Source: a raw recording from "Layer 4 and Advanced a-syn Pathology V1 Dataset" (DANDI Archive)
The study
Alpha-synuclein preformed fibrils, which seed Lewy-like aggregates, were injected into mouse primary visual cortex (V1), and neuronal calcium was later imaged there in vivo, in layer 4 and, in another mouse line, at an advanced stage of pathology.

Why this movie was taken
It is one of many runs in the collection, not chosen for what it shows. It shows live Scnn1a-Cre:GCaMP8s mouse 1160, 4 months after injection; the file does not say whether it got fibrils or was a control. The run is labelled DG, read as drifting gratings; stimulus times are not stored. Two-photon imaging of GCaMP8s, mainly in layer 4 excitatory neurons, brighter when they fire; aggregates are not labelled. Left: fluorescence, fixed contrast. Right: dF/F in the same field against each pixel's 30th percentile in this clip, black 0% to white +82%; fine speckle is noise, embossed edges are tissue motion. 150 frames, 0.4 s apart, each averaging 4 raw frames (10 Hz); clip time 0 to 59.6 s, from raw frames 45-644 of 1500. Rigidly aligned and smoothed; bleaching not corrected. Spatial scale not recorded; the picture may be rotated or mirrored.

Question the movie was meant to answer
During a visual stimulation run, which cells in this field change in brightness, when, and are the changes isolated or shared between cells?

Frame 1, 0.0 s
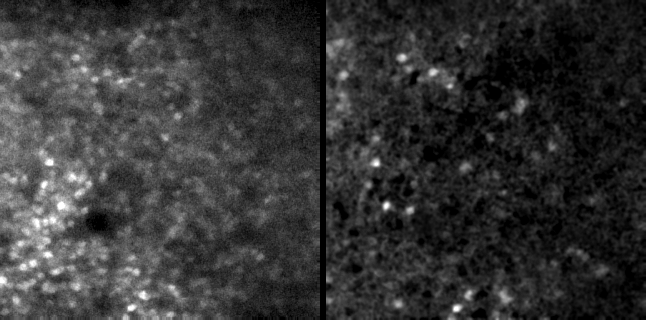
Layer 4 excitatory neurons of mouse V1 receive the main thalamic input carrying visual signals and pass it to the other cortical layers; in other work on mouse V1, many respond selectively to the orientation and direction of gratings. In these cells, spikes open voltage-gated calcium channels, calcium binds GCaMP8s and the cell body brightens, then dims over some hundreds of milliseconds as calcium is cleared, so each 0.4 s frame sums the recent firing. The run probes which neurons are driven together during presumed drifting gratings, in a mouse whose fibril or control status is unknown.

Small, round somata crowd one flank of the field, densest beside a dark, unlabelled gap that is probably a blood vessel. Elsewhere the labelling is dimmer and hazier, perhaps from weaker expression, a different depth or poorer optical access, so quiet tissue there cannot be read as lost neurons.

At the start, activity is sparse: roughly a dozen or two separate somata stand well above their own baselines, including a short row of neighbours, while most of the densely labelled cells are near theirs. High resting fluorescence is therefore not the same as firing. Without stimulus times, these cells could be visually driven or spontaneously active.

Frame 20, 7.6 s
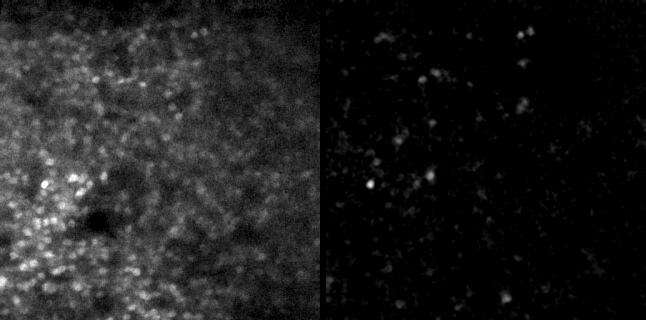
The active set of layer 4 neurons turns over within a few seconds, as expected if different cells are driven by successive stimuli, though spontaneous firing would look similar. One soma already active at the start stays bright to 4.0 s, joined for part of that time by an adjacent cell, and drops sharply at 4.4 s. As it fades, a different soma in the dense flank and one beside the dark gap brighten, and both are still elevated at 7.6 s. Outlasting a single calcium transient, these signals suggest repeated firing. A close pair far from them brightens together by 6.4 s, perhaps through shared input, while another flank cell lights up at 1.6 s and fades after about two seconds.

The diffuse signal between somata sags after about 4.4 s and loses nearly a tenth within one frame at 7.6 s. That is too fast for bleaching. Tissue motion smears cells around 4.4–5.6 s, but smearing spreads light rather than removing it and has eased by then, so reduced axonal and dendritic activity is the better candidate. The dark, honeycomb-like somata at 5.2–6.4 s are not evidence of silencing.

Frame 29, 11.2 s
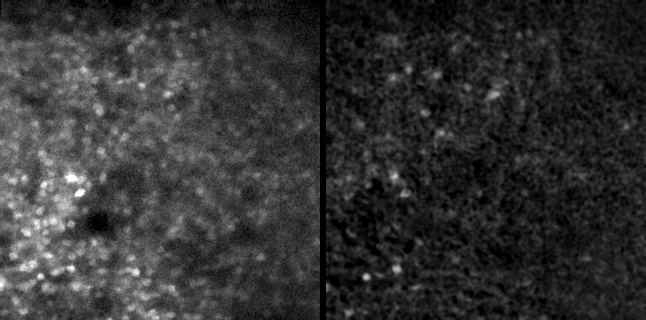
The layer 4 neurons hand activity on again, mostly as separate cells with different time courses. The flank soma and the cell beside the dark gap fade between 7.6 and 8.8 s, as does the distant close pair, whose two members decline together. Meanwhile two somata deep in the dense flank switch on by 8.8 s: one fades within about a second, while the other stays elevated through 11.2 s, which implies continued firing rather than a single brief burst. By 11.2 s another cell near it, two beside the gap and several scattered cells stand out, although tissue motion embosses the flank.

The field-wide haze also rises by 8.0 s, falls to a minimum near 10.0 s and returns by 11.2 s. In this recording the haze gains about twice as much in the brightest tissue as in the dimmest, which scattered stimulus light would not do. Shared neuropil activity is the likelier source, with focus drift still possible, so the lull near 10 s is not proof that most cells fell silent.

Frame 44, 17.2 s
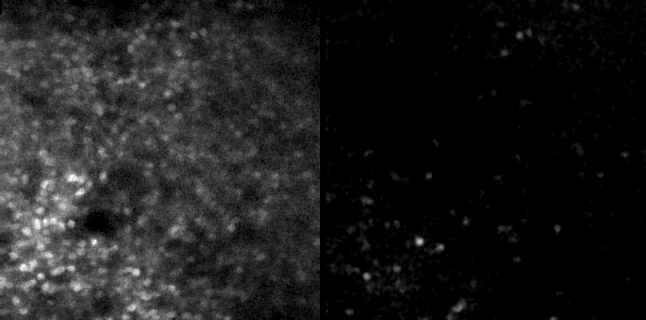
The layer 4 neurons now share a partial episode of firing: several widely separated cells strengthen together, with different onsets. A soma beside the dark gap is weakly active from about 12 s, jumps at 14.0 s, is intensely bright at 14.4–16.0 s and remains elevated at 17.2 s, longer than a single calcium transient, so it probably keeps firing. A cell across the gap builds to about 15.6 s, a deep flank cell peaks at 14.4–15.2 s beside the soma that has stayed elevated since about 8 s, and a distant cell lights up by 14.4 s and fades after 15.2 s. The distant close pair active around 6–8 s brightens again by 15.6 s. Shared visual drive to cells with similar tuning could explain the overlap, as could spontaneous network activity; most of the flank does not join.

The haze rises towards 15.2 s, then collapses across the whole field from 16.8 to 17.2 s, while individual somata still stand out sharply. Stimulus light switching off is a poor explanation, because the haze scales with resting fluorescence rather than being uniform. Reduced neuropil activity fits better, but it does not show that the network fell silent.

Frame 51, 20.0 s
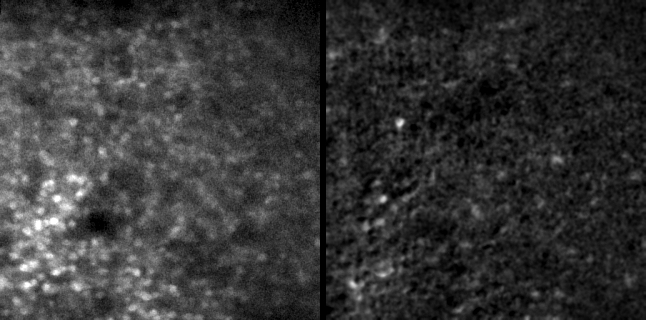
The layer 4 neurons swap one active group for another. The soma beside the dark gap dims gradually from 17.2 to 18.4 s and is only weakly elevated by 19.2 s, as expected if its firing tapers off and calcium is cleared; its neighbour fades sooner. Between 18.4 and 19.2 s a new set switches on: one soma in the upper dense flank becomes intensely bright, with two weaker cells nearby, a deep flank cell and at least one cell far across the field. The brightest stays high at 19.6 s and has declined by 20.0 s, when a previously quiet soma outside the flank abruptly lights up, so the onsets are not all shared.

The haze stays low to 18.4 s and returns with this new set. A new stimulus driving similarly tuned cells and their neuropil would fit, as would a spontaneous network event. A focus shift could add to the haze, but does not readily explain the few bright somata. Motion embosses the flank at 20.0 s, so its weaker cells there are uncertain.

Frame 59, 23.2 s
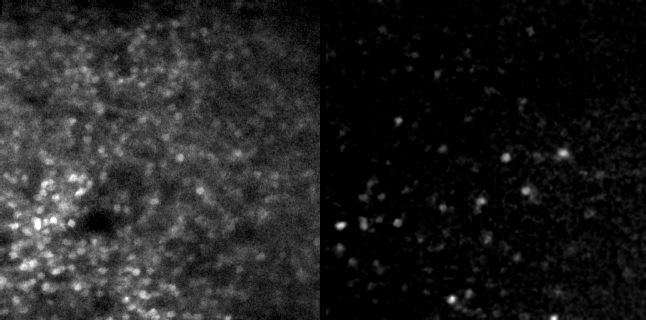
The layer 4 neurons change groups again, and this time most of the newly active cells lie outside the dense flank. The isolated soma that lit up at 20.0 s peaks at 21.2–21.6 s, then falls to about half by 22.8 s and remains visible at 23.2 s, consistent with a burst of repeated firing followed by slowing discharge and calcium clearance. A soma in the upper flank follows at 21.2–22.0 s and fades. Two well-separated distant cells are clearly bright by 22.0 s and stay so through 23.2 s; others there join by 22.8 s, along with a cell at the outer edge of the flank. These staggered but overlapping signals could reflect similarly tuned cells sharing visual drive, or spontaneous network activity.

The haze is raised at 22.0 s and collapses by 23.2 s, while somata sharpen across the field. The brightest cells rose before this, so their firing is credible; the many faint spots at 23.2 s may partly reflect refocusing or steadier tissue.

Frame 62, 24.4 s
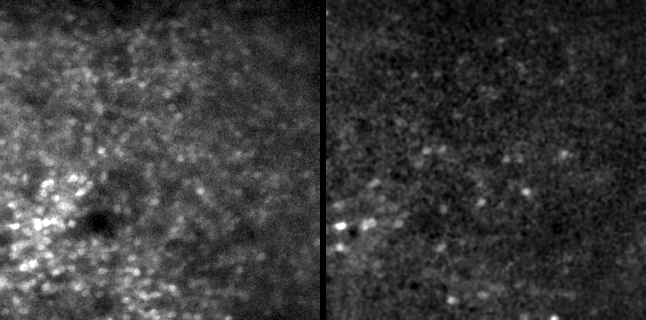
The layer 4 neurons shift activity back towards the flank while the distant group breaks up cell by cell. Two of the distant somata that had been bright since about 22 s fade by 24.4 s, but a neighbour among them stays strong. That mismatch suggests each cell's firing tapers off separately, since a focus change should dim them more evenly. A deep flank cell also declines after 23.6 s, and a cell across the dark gap peaks around 24.0 s and then drops.

Meanwhile the soma at the flank's outer edge remains active and brightens further at 24.4 s, with the cell below it strengthening and another appearing beside an already active soma. Away from the flank, one soma rises at 24.0 s beside a neighbour that was already mildly active. The neighbour gains little beyond the surrounding haze, so the two do not clearly share an onset.

The haze returns across the field at 24.0–24.4 s, submerging many of the faint spots seen at 23.2 s, which supports treating them cautiously. It probably comes largely from neuropil; only the distinct somata are firm evidence of firing.

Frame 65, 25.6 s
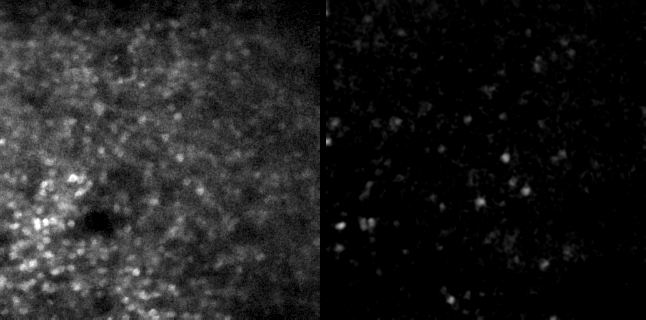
The layer 4 neurons keep part of the current group firing while other members drop out. The soma at the flank's outer edge and the adjacent cells inward of it stay elevated throughout, so they probably keep firing. Their dimming at 25.6 s partly reflects the loss of haze around them. The soma that rose at 24.0 s is nearly gone by 25.6 s, a burst of little more than a second, and its neighbour fades as well.

Away from the flank, the long-active distant soma persists, and a cell between it and the dark gap holds its signal through 25.6 s as its surroundings darken. Another soma close by, already bright at 23.6 s and fainter at 24.4–24.8 s, recovers modestly by 25.2 s, so this is renewed rather than first firing. A cell at the field's edge comes on at 24.8 s, peaks near 25.2 s and weakens.

The haze slips from 24.8 s and collapses at 25.6 s. The somata that hold steady against this drop are the firmest evidence of continued firing. Overlapping drive to similarly tuned cells would fit, as would spontaneous activity; the collapse itself does not show that the network went quiet.

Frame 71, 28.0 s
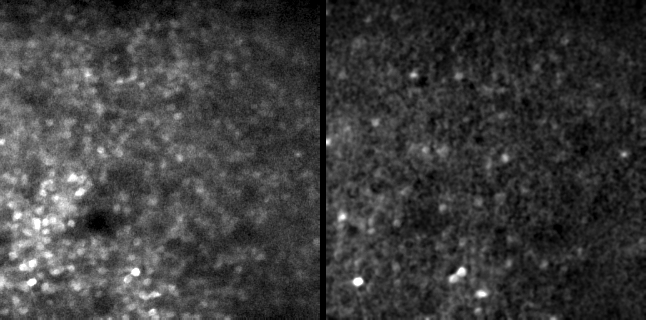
The layer 4 neurons let one active group run down, then switch on another mainly deep in the flank. The soma at the flank's outer edge and its inward neighbours weaken by 26.4-26.8 s. A cell between the gap and the distant group stays bright through 26.8 s and then fades, so firing again tapers off cell by cell.

At 27.2 s one deep flank soma goes from near baseline to intensely bright within a single frame and stays so through 28.0 s, probably through continued firing. Another deep soma begins modestly then, and by 28.0 s brightens sharply with an adjoining cell. A third nearby soma also strengthens, while one below it flashes and fades. Similarly tuned cells joining a new stimulus would fit, as would a spontaneous event.

The haze rises at 27.2 s, drops at 27.6 s and surges at 28.0 s. The new somata outlast the dip, which supports real firing, but motion makes the paired bright-dark spots at 28.0 s doubtful.

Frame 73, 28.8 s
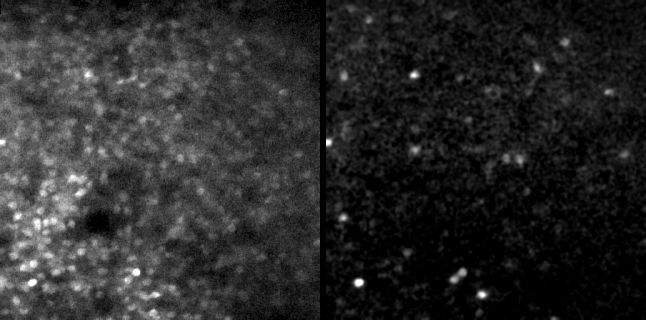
The layer 4 neurons hold the deep-flank group partly active while scattered cells elsewhere join it. The intensely bright deep soma stays near its peak through 28.8 s, as does the third soma nearby, so both probably keep firing. The adjoining pair dims from 28.4 s, but much of that loss is shared with the haze around it, so its firing may have changed little by 28.8 s. Another flank cell flickers on at 28.4 s and is already weaker at 28.8 s.

Beyond the flank, several separated somata brighten at 28.4–28.8 s, and a cell beside an already active one switches on by 28.8 s. One soma whose bright-dark pattern I called doubtful at 28.0 s is now bright without its dark partner, so its activity looks genuine.

The haze persists at 28.4 s, then collapses by 28.8 s, 4 s after the fall that began at 24.8 s and in step with earlier falls at 16.8 s and, more weakly, 20.8 s. Four other grating runs in this dataset, three from other mice, carry the same 4 s beat; a spontaneous run from this mouse does not. A regular stimulus cycle therefore probably drives the diffuse signal. In other work, mouse V1 neuropil responds to gratings more reliably than nearby cells (PMC5519560).

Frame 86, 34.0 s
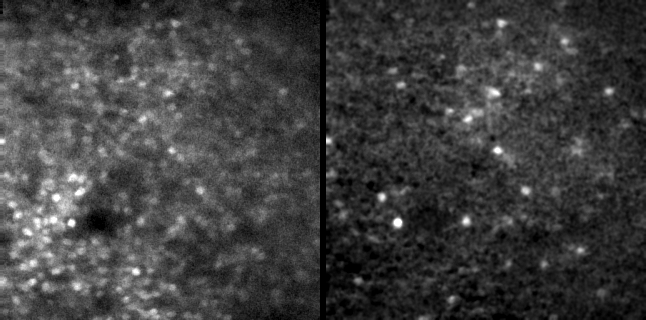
The layer 4 neurons let the deep-flank group run down over several seconds, then recruit a new group mainly beyond the flank. The intensely bright deep soma stays elevated until about 32.4 s and has lost most of its signal by 34.0 s. The third soma drops below half its peak by 29.6 s and partly recovers at 30.0–30.4 s before fading, so its firing wanes earlier and unevenly, and the pair fades slowly. Two distant somata persist throughout, while one between them and the flank builds from 28.8 s to a peak near 31.6 s and remains active at 34.0 s.

A cell beside the dark gap, faint at 32.4 s, is clearly active by 32.8 s and intense by 33.6–34.0 s. Several scattered somata join it at 34.0 s, one already rising at 33.2 s; shared visual drive or a spontaneous event could recruit them.

The haze falls again at 32.8 s, keeping the 4 s beat, and returns by 33.6–34.0 s. The return is patchy, at about 25% above baseline around the newly active cells but 5–11% in the lower flank, which points towards local neuropil activity rather than a uniform light leak, although uneven motion or focus remains possible.

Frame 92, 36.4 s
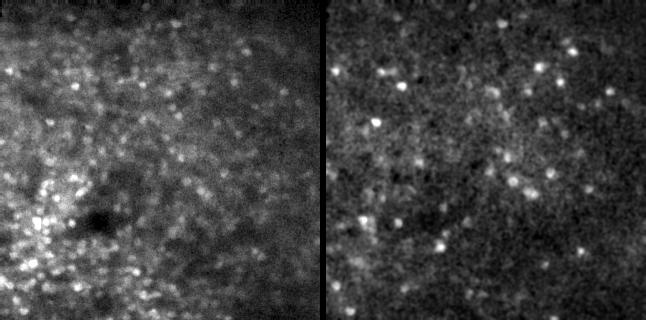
The layer 4 neurons let one group wind down and switch on another, more widely scattered one. The soma beside the dark gap stays intense to about 34.8 s, then declines stepwise but is still strongly elevated at 36.4 s, as expected if firing tapers and calcium is cleared. A cell across the gap fades in parallel, and most of the group that lit up at 34.0 s declines, while two distant somata remain active.

From 35.6 s new cells join with staggered onsets. One at the field's edge lights up first. A soma between it and the flank rises at 35.6 s and is intense by 36.0 s, when another beyond the gap switches on. A loose chain of neighbours also strengthens, and a flank cell follows at 36.4 s. By then about 30 cells are active at once, roughly three times the typical number so far. Shared visual drive to similarly tuned cells would fit, as would a spontaneous event.

The haze is lower at 35.2–35.6 s, so sharper focus may have helped reveal the first cells, but several keep brightening as it returns, which favours real firing.

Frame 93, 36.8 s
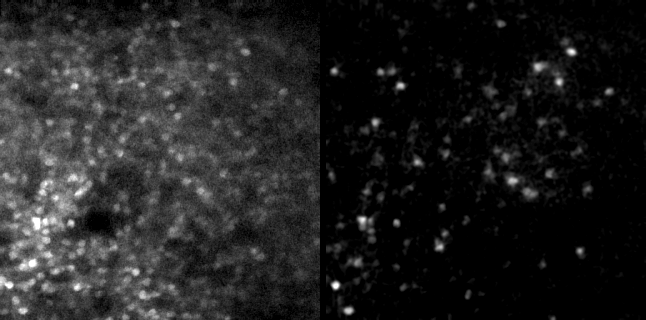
The layer 4 neurons keep nearly the same set of cells active while the haze around them collapses within one frame, so the set seen at 36.4 s did not depend on the haze. The loose chain, the distant somata, the edge cell and the flank cell all remain above baseline. Several are dimmer, including the two intense somata beyond the dense flank, but a similar loss of background could account for much of that, so I would not read it as a shared end to firing.

One soma deep in the flank goes the other way and rises to intense against the falling background, making it the clearest candidate for fresh firing, visually driven or spontaneous. Its neighbour dims slightly but by less than its surroundings, so it probably holds its activity.

The haze loses about a fifth of the field's signal here, again 4 s after the previous fall of this series, so the likely trigger is the end or change of a stimulus. It gains and loses more where resting fluorescence is high, unlike stray stimulus light, and some lingers around the chain and distant cells. Neuropil losing its visual drive fits both features.

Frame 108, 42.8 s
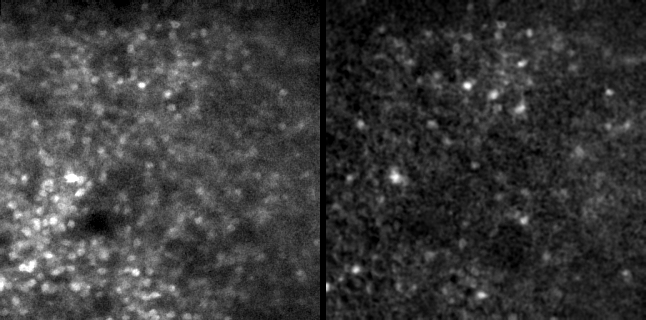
The layer 4 neurons pass activity to a scattered group at 37.6–38.4 s, then settle on a smaller set led by one strongly active cell. The two deep-flank somata decline gradually; the brighter keeps about two-thirds of its peak at 37.6 s and is weak by 38.8 s, as expected from a short burst followed by calcium clearance. The loose chain also declines.

At 37.6–38.4 s a flank cell, a soma beyond the flank and several distant cells light up, and one distant soma stands out at 38.8 s and fades over the next seconds. The soma beyond the flank flares at 38.4 s, falls to about a third by 39.2 s, then is intense from 40.0 to 42.8 s, so it fires twice, the second time in a sustained way. A cell near the dark gap rises modestly from 40.8 s and jumps at 42.0 s, when neighbours of the sustained soma also strengthen. Shared visual drive could recruit this cluster, as could spontaneous activity.

The haze collapses at 38.8 and 41.2 s and returns at 42.8 s, yet the sustained soma stays bright through the second collapse, so its firing is independent of the haze. Embossing makes weaker flank cells uncertain at 42.8 s.

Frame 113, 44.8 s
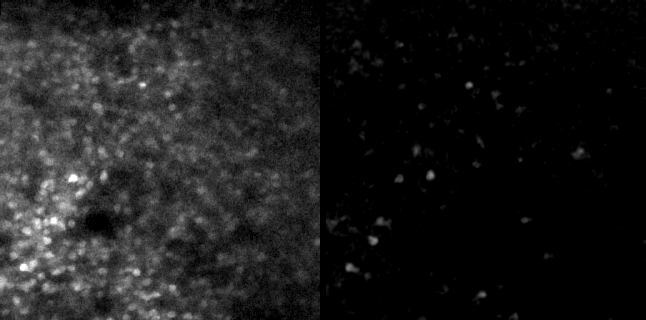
The layer 4 neurons let the 42.8 s cluster run down and recruit a few cells around the dark gap and in the flank. The soma at the flank's upper edge dims sharply by 43.6 s and is only weakly elevated at 44.8 s, while the two neighbours of the sustained soma fade in parallel. The sustained soma weakens but still stands out, so it probably fires less rather than stopping. A distant cell beyond the gap peaks at 43.2–43.6 s and then falls, whereas another, farther out, rises from 43.2 s and persists.

A soma bordering the gap appears at 44.0 s during tissue motion, but remains compact and bright at 44.4–44.8 s, which supports real firing. One flank cell comes on at 43.6 s, and two below it follow by 44.4 s. These staggered onsets fit changing visual drive or spontaneous activity.

The haze rises at 43.2 s, falls in stages and collapses at 44.8 s. Part of the shared dimming may come from that loss, but the newly active somata outlast it.

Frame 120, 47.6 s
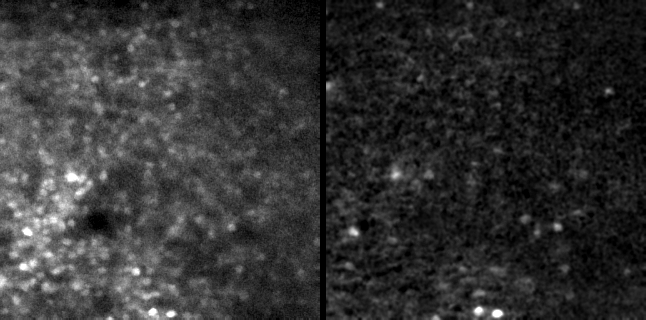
The layer 4 neurons let the 44.8 s group run down, reach a brief lull near 45.6 s, then recruit separate cells one after another. A distant soma, faint until 45.6 s, flares by 46.4 s and declines afterward, as expected from a short burst followed by calcium clearance. A deep flank soma jumps from near baseline to intense at 46.8 s and holds to 47.6 s, so it probably keeps firing. One soma at the field's lower edge builds from 46.0 s, and its neighbour joins sharply by 47.6 s, when a distant cell beyond the gap also strengthens. The flank's upper-edge soma brightens more slowly within a local glow, perhaps from nearby neuropil or an out-of-focus cell.

The haze rises by 46.8 s, while the cells stay in place across 46.0–46.8 s. The staggered onsets are therefore not explained by a sideways displacement; a change of stimulus or of arousal could contribute to both haze and firing. Individual cells' visual and spontaneous drive remain indistinguishable; faint signals at the borders are uncertain.

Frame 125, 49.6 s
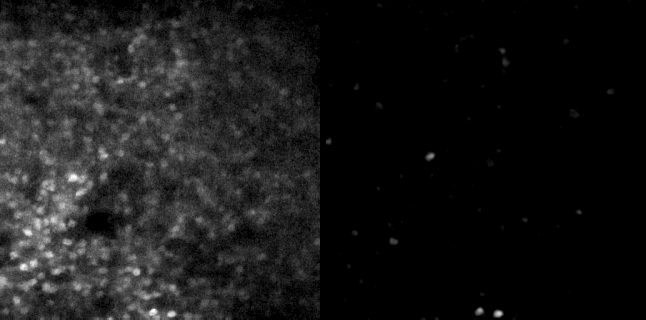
The layer 4 neurons let most of the 47.6 s group run down while a few cells take over, leaving a sparse active set. The lower-edge neighbours stay elevated throughout, one dimming earlier than the other, so they probably keep firing at different rates. The deep flank soma holds to 48.4 s and is only faintly elevated by 49.6 s. The upper-edge soma also fades, although it remains bright in raw fluorescence, consistent with a high resting signal.

A soma just above the dark gap appears faintly at 48.0 s, is intense at 48.4–48.8 s and still stands out at 49.6 s, whereas its neighbour peaks earlier and fades. One flank cell flashes at 48.4 s and is nearly gone a frame later; another, bordering the gap, builds to 49.2 s. A diffuse patch far from the flank leaves a weak close pair, perhaps from local neuropil and somatic activity.

The haze drops at 48.8 s, on the same 4 s beat, and falls further by 49.6 s. Loss of visually driven neuropil signal could therefore account for part of the shared dimming. The handover between somata fits visual or spontaneous drive.

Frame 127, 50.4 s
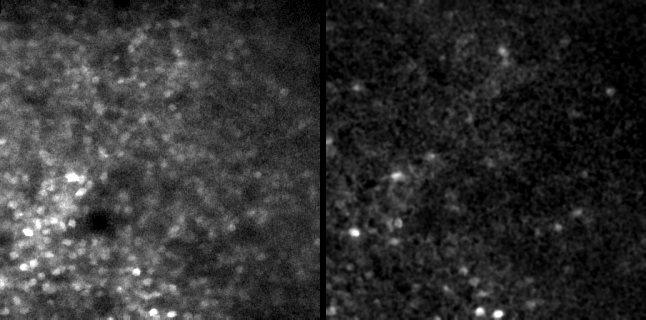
The layer 4 neurons bring flank cells back into the active set while the soma just above the dark gap holds a lower level of activity. That soma keeps the same brightness from 50.0 to 50.4 s, a little over half its 48.4 s peak; it stands out less only because the haze around it rises. The deep flank soma that fired at 46.8–48.4 s, faint at 49.6 s, strengthens at 50.0 s and is intense by 50.4 s, the clearest new firing here and a second episode within 4 s. The upper-edge soma also brightens again, and a small cell bordering the gap appears. The lower-edge pair stays strongly elevated, implying continued firing.

The haze returns in two steps and is stronger over the flank and nearby tissue than at the far upper side, which would fit neuropil activity. The cells stay in register through 50.4 s, so a sideways displacement does not explain these rises, although focus change or arousal remains possible. Dark patches beside the upper-edge soma make its rise less certain than the flank soma's.

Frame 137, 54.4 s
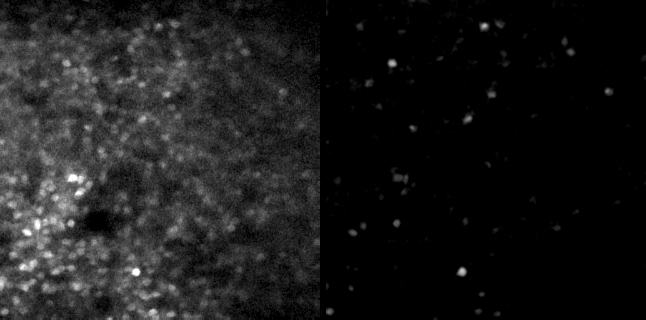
The layer 4 neurons pass activity from the flank and lower edge to scattered cells well beyond the flank's upper edge. A soma below the dark gap, weak at 50.4 s, is intense by 51.2 s, fades by half to 53.2 s, then brightens again at 54.0 s and stays up as the haze falls, so it probably fired a second time. The flank soma and lower-edge pair decline over about three seconds, as expected when firing tapers and calcium is cleared. A deep flank soma builds through 51–52 s to an intense peak at 52.8 s and fades by 54 s. The upper-edge signal resolves into two neighbouring somata at 51.6 s and then weakens, while the small cell bordering the gap stays active.

By 53.2 s one soma above the flank becomes strongly active and remains so; several others there stand out by 54.4 s. Shared visual drive or spontaneous activity could recruit them.

The haze falls from 52.8 s, again on the 4 s beat, and at 53.2 s persists only around this emerging group, suggesting local neuropil activity. It partly returns and collapses everywhere at 54.4 s, where sharper focus may help reveal the fainter somata.

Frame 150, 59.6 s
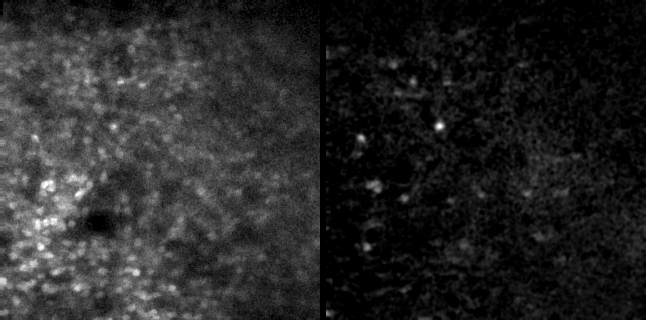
The layer 4 neurons return activity to the flank, fall into a lull, then begin recruiting again as the clip ends. The soma below the dark gap dims by 55.2 s as an upper-flank soma rises. By 56.0 s that soma is active with its neighbours and a deep flank soma has lit up abruptly, with two cells at the field's edge also active. The deep soma stays intense through 56.8 s as the haze drops, so its firing is credible. The diffuse signal then reaches its lowest level, nearly a fifth below baseline at 57.2 s. The deep soma and upper-flank cells dim to about a third by 58.0 s yet still stand out from their darkened surroundings, so the lull is partly a loss of neuropil signal.

A soma above the gap begins at 58.4 s, before the haze returns, and is intense at 59.6 s, when another beyond the flank joins. Motion makes weaker flank signals uncertain.

Over the minute, small, changing groups overlap with staggered onsets rather than firing as one population. The haze has fallen every 4 s from 12.8 to 56.8 s, which points to a regular visual cycle, but no such beat was detected in the pooled turnover of somata, so visual and spontaneous firing of single cells remain unresolved. Nothing here can be attributed to alpha-synuclein pathology.

